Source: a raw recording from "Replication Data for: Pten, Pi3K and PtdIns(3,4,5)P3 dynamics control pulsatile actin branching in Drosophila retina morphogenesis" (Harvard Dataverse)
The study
The authors image live Drosophila retinas (pupal, inferred; exact age not recorded) by confocal microscopy, comparing wild type with eyes in which Pten, Pi3K or Rac is altered, using reporters of junctions, actin, myosin II and PIP3 signalling. Pi3K makes PIP3 and Pten removes it.

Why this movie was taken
It is one of six one-minute laser ablation recordings, three from one wild-type eye and three from one pten3 mutant eye (EGUF method), made to compare how cell contacts respond to cutting. This is ablation 1 of 3 in the mutant eye; the ablations were about 2 min apart. Grey is alpha-Catenin::Venus, marking adherens junctions, in a face-on view of ommatidia. Single plane, cropped, smoothed, enlarged 2x, fixed contrast, gamma 0.8; 0.050 µm per pixel. 120 frames, 0.5 s apart (archive note; no printed clock), 0 to 59.5 s. The time and position of the cut, and any pause for it, are not recorded; the cut is inferred to fall within the first few seconds. Frame-to-frame graininess is photon noise, and movement out of the plane cannot be followed.

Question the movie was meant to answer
When one cell contact is cut in a pten3 mutant eye, do its ends and the surrounding junctions move, and if so how far and how fast?

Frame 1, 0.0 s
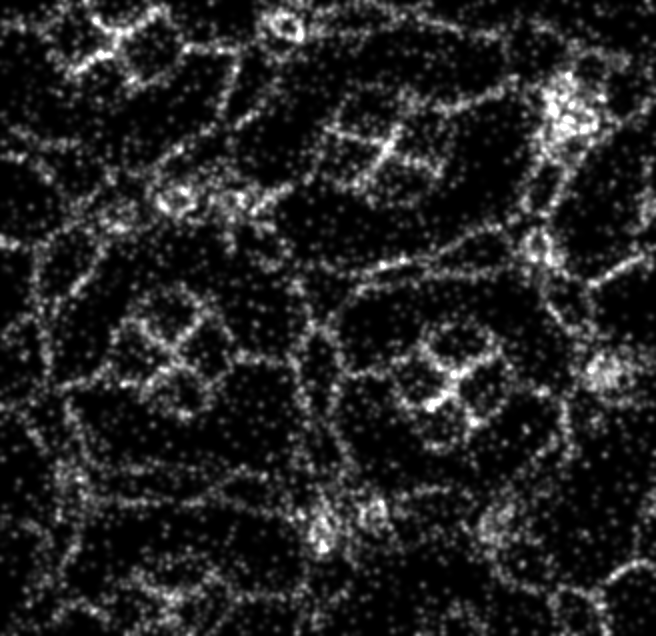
The tissue is a Drosophila retinal epithelium seen face-on at its adherens junctions, where alpha-Catenin couples the E-cadherin complex to actin. In each ommatidium, four cone cells form a central quartet, two large primary pigment cells wrap around them, and narrow lattice cells and small bristle groups separate neighbouring units. The two complete ommatidia in the lower half show this plan clearly: primary cells meet each other along short contacts on either side of the quartet, and the compact, bright rings at lattice corners are probably bristle groups.

In such epithelia, actomyosin pulls on junctions while adhesion and neighbouring cells resist. Pten normally removes PIP3, so these mutant cells are expected to carry excess PIP3, which could alter actin or myosin at contacts. Cutting one contact tests that balance: the initial recoil speed reflects its tension relative to local drag, and the distance its ends travel reflects how far the tissue relaxes.

For now the network is largely connected. alpha-Catenin is strongest at contacts between cone cells and patchy along the lattice. It is faint where the lattice passes between the three central ommatidia, but low signal, junction tilt or damage could each explain that, so this frame alone cannot show whether the cut has happened.

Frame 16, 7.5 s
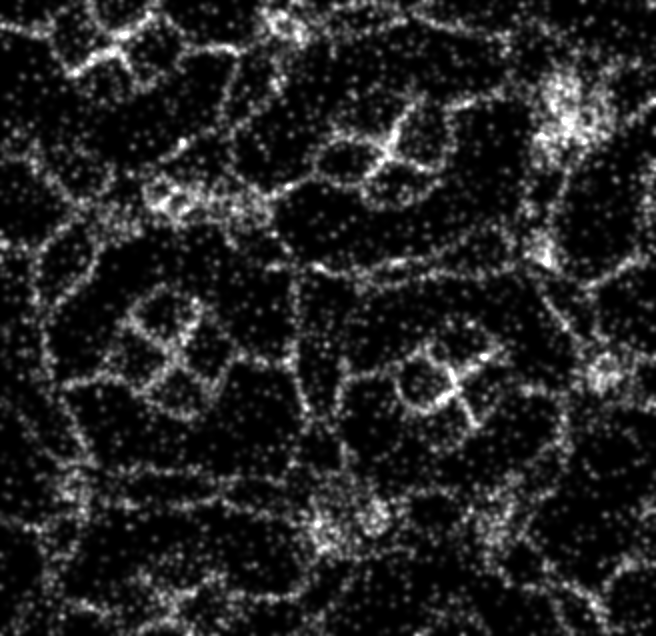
The lattice between the two lower ommatidia springs open, probably because the laser cut the short contact where two lattice cells meet end to end. This contact pinches the primary-cell borders of the two ommatidia to about 0.8 µm apart, and the pinch is still intact at 1.5–2.0 s. From about 2.5 s it can no longer be followed, and the left end alone has moved about 0.5 µm within a second. By 5.0–7.5 s the borders are about 2.3 µm apart at the former pinch, and the left one is now nearly straight.

The opening is therefore fastest in the first seconds after about 2 s and then slows. Such fast movement in opposite directions fits passive recoil: the cut contact had been pulling the borders inward, and its loss lets the surrounding junctions relax against drag and elasticity. Actomyosin remodelling in other epithelia usually takes tens of seconds or longer. The corners where the primary-primary contacts meet the borders respond less, parting from about 2.4 to 2.7 µm, and the neighbouring cone quartets separate by only about 0.1 µm, so the response is mostly local. The right border above its corner loses about half its alpha-Catenin signal, so the position of that end is uncertain for the first few seconds; bleaching, damage or tilt could explain the loss. The first frame, left undecided earlier, most likely precedes the cut.

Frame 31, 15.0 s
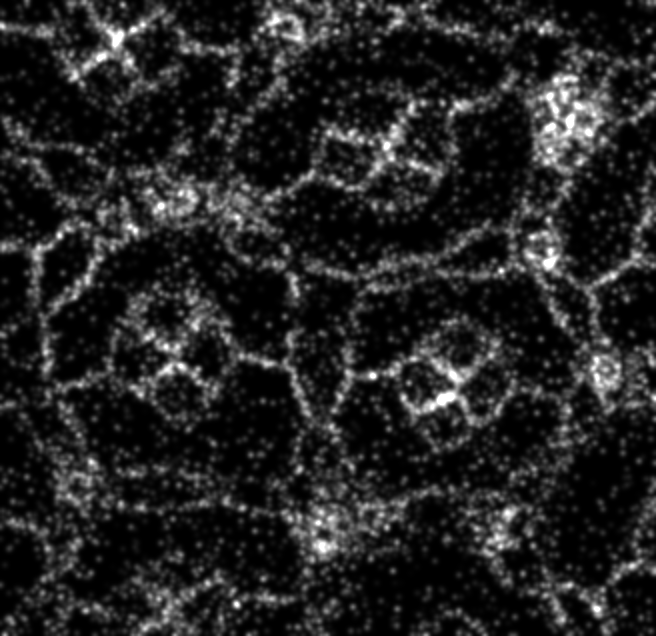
The recoil has slowed but not stopped: the lattice between the two lower ommatidia keeps opening. At the former pinch the primary-cell borders part from about 2.3 µm at 5.0–7.5 s to 2.8 µm by 12–15 s, and the corners where the primary-primary contacts join them from about 2.7 to 2.9 µm. Uncut lattice elsewhere keeps its width, so this is not drift or noise. A fast phase followed by slow widening is what a viscoelastic tissue would do, as cells and intact junctions yield gradually to the new force balance.

By 15.0 s both borders bow away from the lattice at these corners, so the primary-primary contacts probably pull outward now that the cut contact no longer opposes them. In wild-type fly eyes these contacts carry more myosin II than the contacts between cone cells [PMC5443664]. Below this level the borders taper to a narrow neck that stays about 1.1 µm wide, showing that the separation is confined to part of the lattice. No bright alpha-Catenin contact re-forms across the opened space, so junction repair is not evident. The neighbouring cone quartets and lattice corners keep their arrangement, again indicating a mostly local response.

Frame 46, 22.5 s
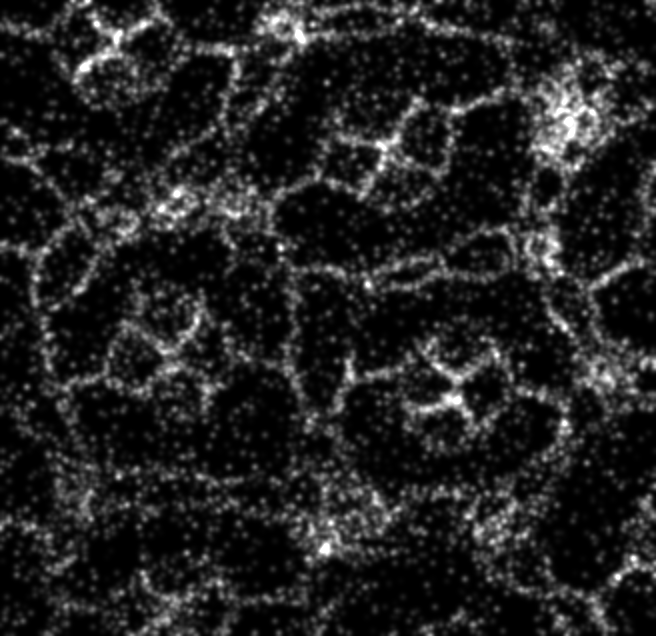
The cut lattice goes on yielding slowly. Between the two lower ommatidia, the primary-cell borders part by another 0.15 µm or so, reaching on average about 3.0 µm at both the former pinch and the primary-primary corners. The opened space is widest toward the lattice corner above and tapers to the same narrow neck below, which does not widen. The change is hard to see between single noisy frames, but averaging the interval separates it clearly from uncut lattice, whose width holds steady.

The fast recoil released much of the stored tension, and what follows looks like creep: junctions and cell cortices probably remodel or flow under the remaining outward pull. Each primary-primary contact shortens slightly as its corner moves toward a cone quartet that stays nearly still, which fits that pull. The borders neither draw back together nor gain a lasting band of alpha-Catenin, so this marker shows no sign of contractile closure or junction repair yet. The right border's upper part looks especially faint at 22.5 s, but it recovers within half a second, and noise or slight tilt out of the plane explains this better than lost adhesion. The neighbouring cone quartets, lattice cells and bristle groups stay connected and in place.

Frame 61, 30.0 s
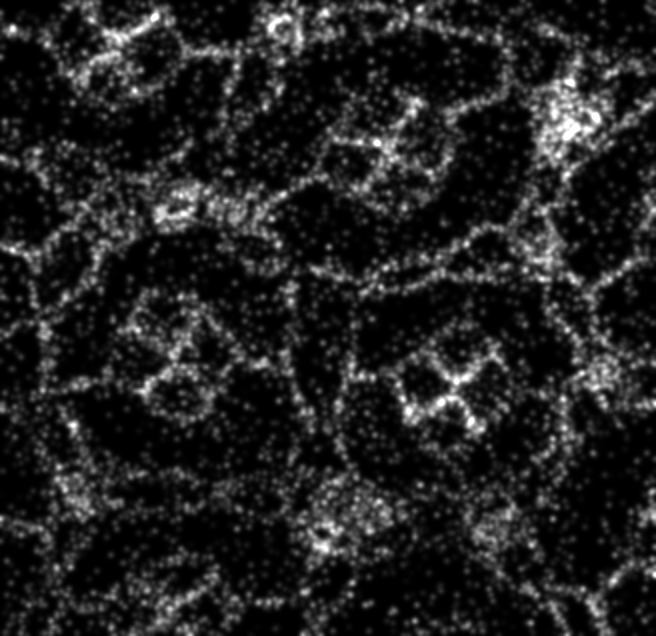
The cut lattice still creeps open, with no sign of closure. From 22.5 to 30.0 s the primary-cell borders of the two lower ommatidia average about 3.2 µm apart at the primary-primary corners, some 0.15 µm more than in the previous interval, and about 3.1 µm at the former pinch. Small shifts reverse between neighbouring frames, yet the average moves outward while the neck below holds its width. The right border's upper part, very faint at 22.5 s, is traceable again by 25.0 s and at 30.0 s, which supports noise or slight tilt rather than lost adhesion, although it remains dimmer than the left border.

The intact junctions are therefore probably taking over the load that the cut contact once carried while slowly giving way. If the cells are recruiting actin or myosin for repair, it has not yet drawn the borders together or rebuilt an alpha-Catenin contact across the gap; this marker cannot show such recruitment directly. Around the wound, the cone quartets and lattice corners keep their arrangement. Whether excess PIP3 altered the recoil's speed or extent can be judged only against the wild-type cuts.

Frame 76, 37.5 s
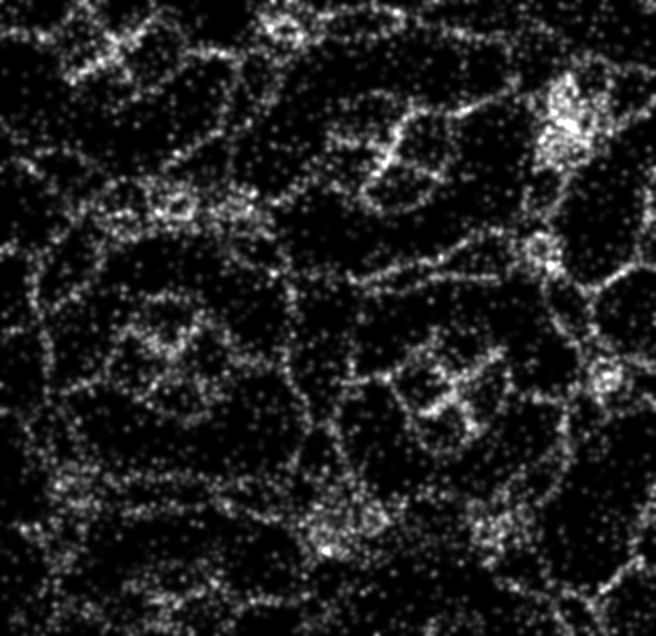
The wound's opening slows further, and nothing closes it. Averaged from 30.5 to 37.5 s, the primary-cell borders of the two lower ommatidia stand about 3.25 µm apart where the primary-primary contacts meet them, only 0.05 µm or so more than in the previous interval, and they still taper to the same neck. This step alone is close to the limit of measurement, but it continues the outward trend. No alpha-Catenin contact has rebuilt across the gap.

A separation that keeps growing ever more slowly fits viscous or plastic creep of the surrounding cells better than a purely elastic recoil, which would have settled within seconds. Purse-string closure in other epithelia usually develops over minutes, so its absence here says little about whether these mutant cells can repair.

The bristle-group rings on the far side of the right ommatidium look crisper at 37.5 s, but they sharpen and blur repeatedly through the interval, so noise or small focus shifts explain this better than junction assembly. The cone quartets and lattice connections persist, so the disturbance has not visibly spread.

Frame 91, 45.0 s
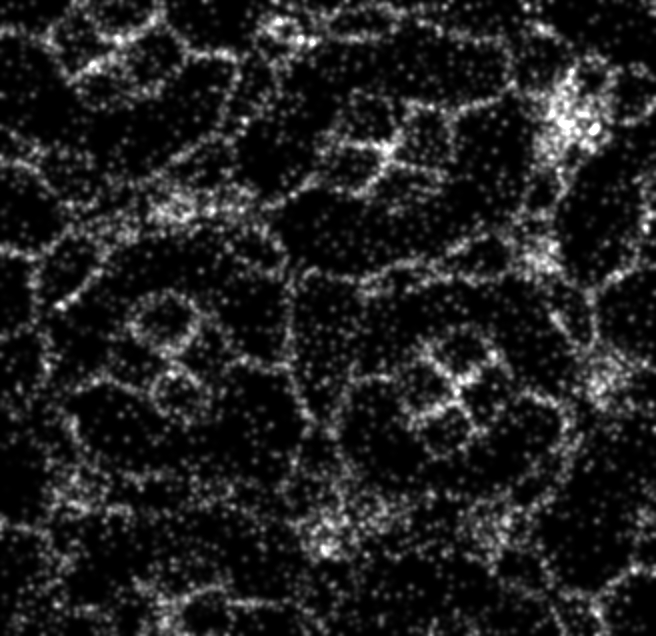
The cut lattice opens only very slowly from 37.5 to 45.0 s and shows no closure. The primary-cell borders of the two lower ommatidia average about 3.3 µm apart, both at the former pinch and where the primary-primary contacts meet them, at most about 0.15 µm more than in the previous interval, and they still converge on the same neck. The right border's upper part is faint again at 45.0 s, but it was traceable half a second earlier, so lost adhesion is unlikely.

These borders probably carry redistributed load, yet alpha-Catenin does not build up steadily along them. That does not rule out a mechanical response: in other systems, tension can unfold alpha-Catenin and recruit vinculin without changing how much alpha-Catenin is present.

In the left ommatidium, two opposite cone cells stand out as crisp rings at 45.0 s. They were blurred at 44.0 s, and contacts far from the cut fluctuate similarly, so noise or focus explains this better than cone-cell rearrangement. The surrounding lattice remains connected.

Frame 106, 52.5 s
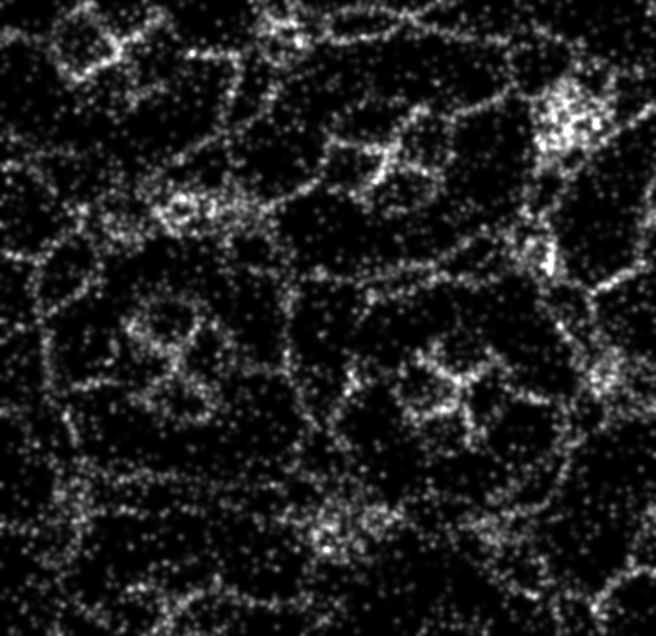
The cut lattice keeps creeping open from 45.0 to 52.5 s, with no closure. The primary-cell borders of the two lower ommatidia average about 3.4 µm apart where the primary-primary contacts meet them and about 3.5 µm at the former pinch, roughly 0.1 µm more than in the previous interval, and they still taper to the same neck. A bright alpha-Catenin patch marks the right-hand meeting point at 52.5 s, but it was weaker a second or two earlier, so it is not evidence of junction reinforcement.

The intact lattice contacts above the right ommatidium show no measurable change in length or course over this interval. In other work on the fly retina, lattice contacts lengthen and shorten in actomyosin-driven pulses over minutes, so this interval is too short to tell whether such pulsing persists in the pten3 cells. The bristle-group ring at that ommatidium's upper corner brightens and blurs repeatedly without changing place, and the cone quartets keep their arrangement, so the disturbance still looks mostly local.

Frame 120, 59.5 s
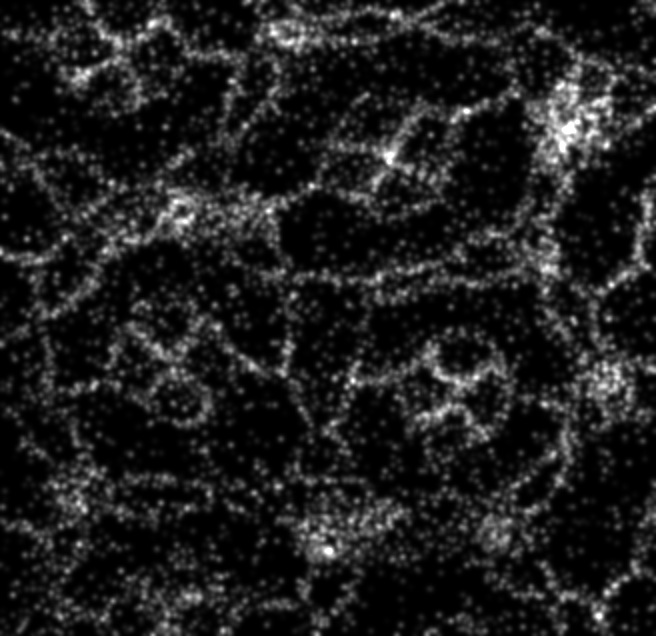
The cut lattice ends the minute still open and barely creeping. The primary-cell borders of the two lower ommatidia average about 3.5 µm apart both at the former pinch and where the primary-primary contacts meet them, within 0.1 µm of the previous interval, and still converge on the same neck. At 59.5 s both primary-primary contacts can be traced from the cone quartets to angled corners in these borders. Since the cut, each of these contacts has shortened by roughly 0.35 µm while the quartets hardly moved, which supports the earlier inference that they pull outward and help hold the space open.

No alpha-Catenin contact has re-formed across the space. It need not be a hole: the lattice cells' apical surfaces may still cover it, which this junction marker cannot show. Intact lattice contacts and cone quartets keep their neighbours.

This pten3 contact was therefore probably under tension, released first in a recoil of seconds and then in a slow yielding over tens of seconds. Whether excess PIP3 changed that tension or the tissue's resistance requires comparison with the other cuts, especially the wild-type ones.

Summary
The retina's apical network balances junctional tension against adhesion and cell elasticity. In each ommatidium, primary pigment cells surround four cone cells, and lattice cells join end to end between units.

At 0.0 s, a short lattice-lattice contact pinches the primary-cell borders of the two lower ommatidia to about 0.8 µm apart. It stays intact to 1.5–2.0 s and is lost from about 2.5 s, when the borders spring apart. This fits passive recoil after a cut at about 2 s. They average about 2.3 µm apart at the former pinch by 5.0–7.5 s and 2.8 µm by 12–15 s.

The borders do not then settle. They keep parting, ever more slowly, to about 3.0 µm by 15–22 s, 3.3 µm by 38–45 s and 3.5 µm in the last seconds, while uncut lattice and the neck below keep their widths. No alpha-Catenin contact re-forms and nothing closes the space. Fast recoil followed by slow creep suggests a viscoelastic tissue. Surrounding cells keep their neighbours.

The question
This movie partly answers the question. The cut contact's ends move roughly 1.1–1.5 µm each, in opposite directions, adding about 2.7 µm to their separation. Somewhat over half of this comes within about 5 s of the cut, an average separation speed of about 0.3 µm/s; the left end moves about 0.5 µm within its first second. Initial speed remains uncertain because any pause is unrecorded and the right end is faint just after the cut.

The primary-primary corners part by about 1 µm, from 2.4 to 3.5 µm, mostly as slow creep, and the lattice corners above the space by about 0.5 µm. The cone quartets separate by only about 0.15 µm. The contact was probably under tension. A wild-type cut in the same dataset also opened within seconds and kept widening, by nearly 4 µm in total, so slow creep is not peculiar to the mutant. One cut from each eye cannot show what loss of Pten changed.

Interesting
1. The neck below the opened space stays about 1.1 µm wide from 0.0 to 59.5 s (high confidence). Another lattice-lattice contact may still hold the borders together there (moderate confidence). Cutting it second, with myosin and membrane markers, would test this.

2. The primary-primary contacts each shorten by about 0.35 µm after the cut while the cone quartets hardly move (high confidence). They may be contracting as the opposing load falls, or recoiling passively (low confidence). The quartets' small separation, about 0.1 µm of it in the first seconds, suggests that some relaxation reaches whole ommatidia (moderate confidence). Myosin II imaging during the cut, and cutting a primary-primary contact, would decide.

3. Before the cut, both primary-cell borders bend sharply into the short contact; afterwards that bend disappears (high confidence). The contact may therefore have carried substantial tension relative to those borders (moderate confidence). Tension inference from pre-cut angles could be compared with recoil and myosin II levels in mutant and wild-type eyes, and after acute myosin inhibition.

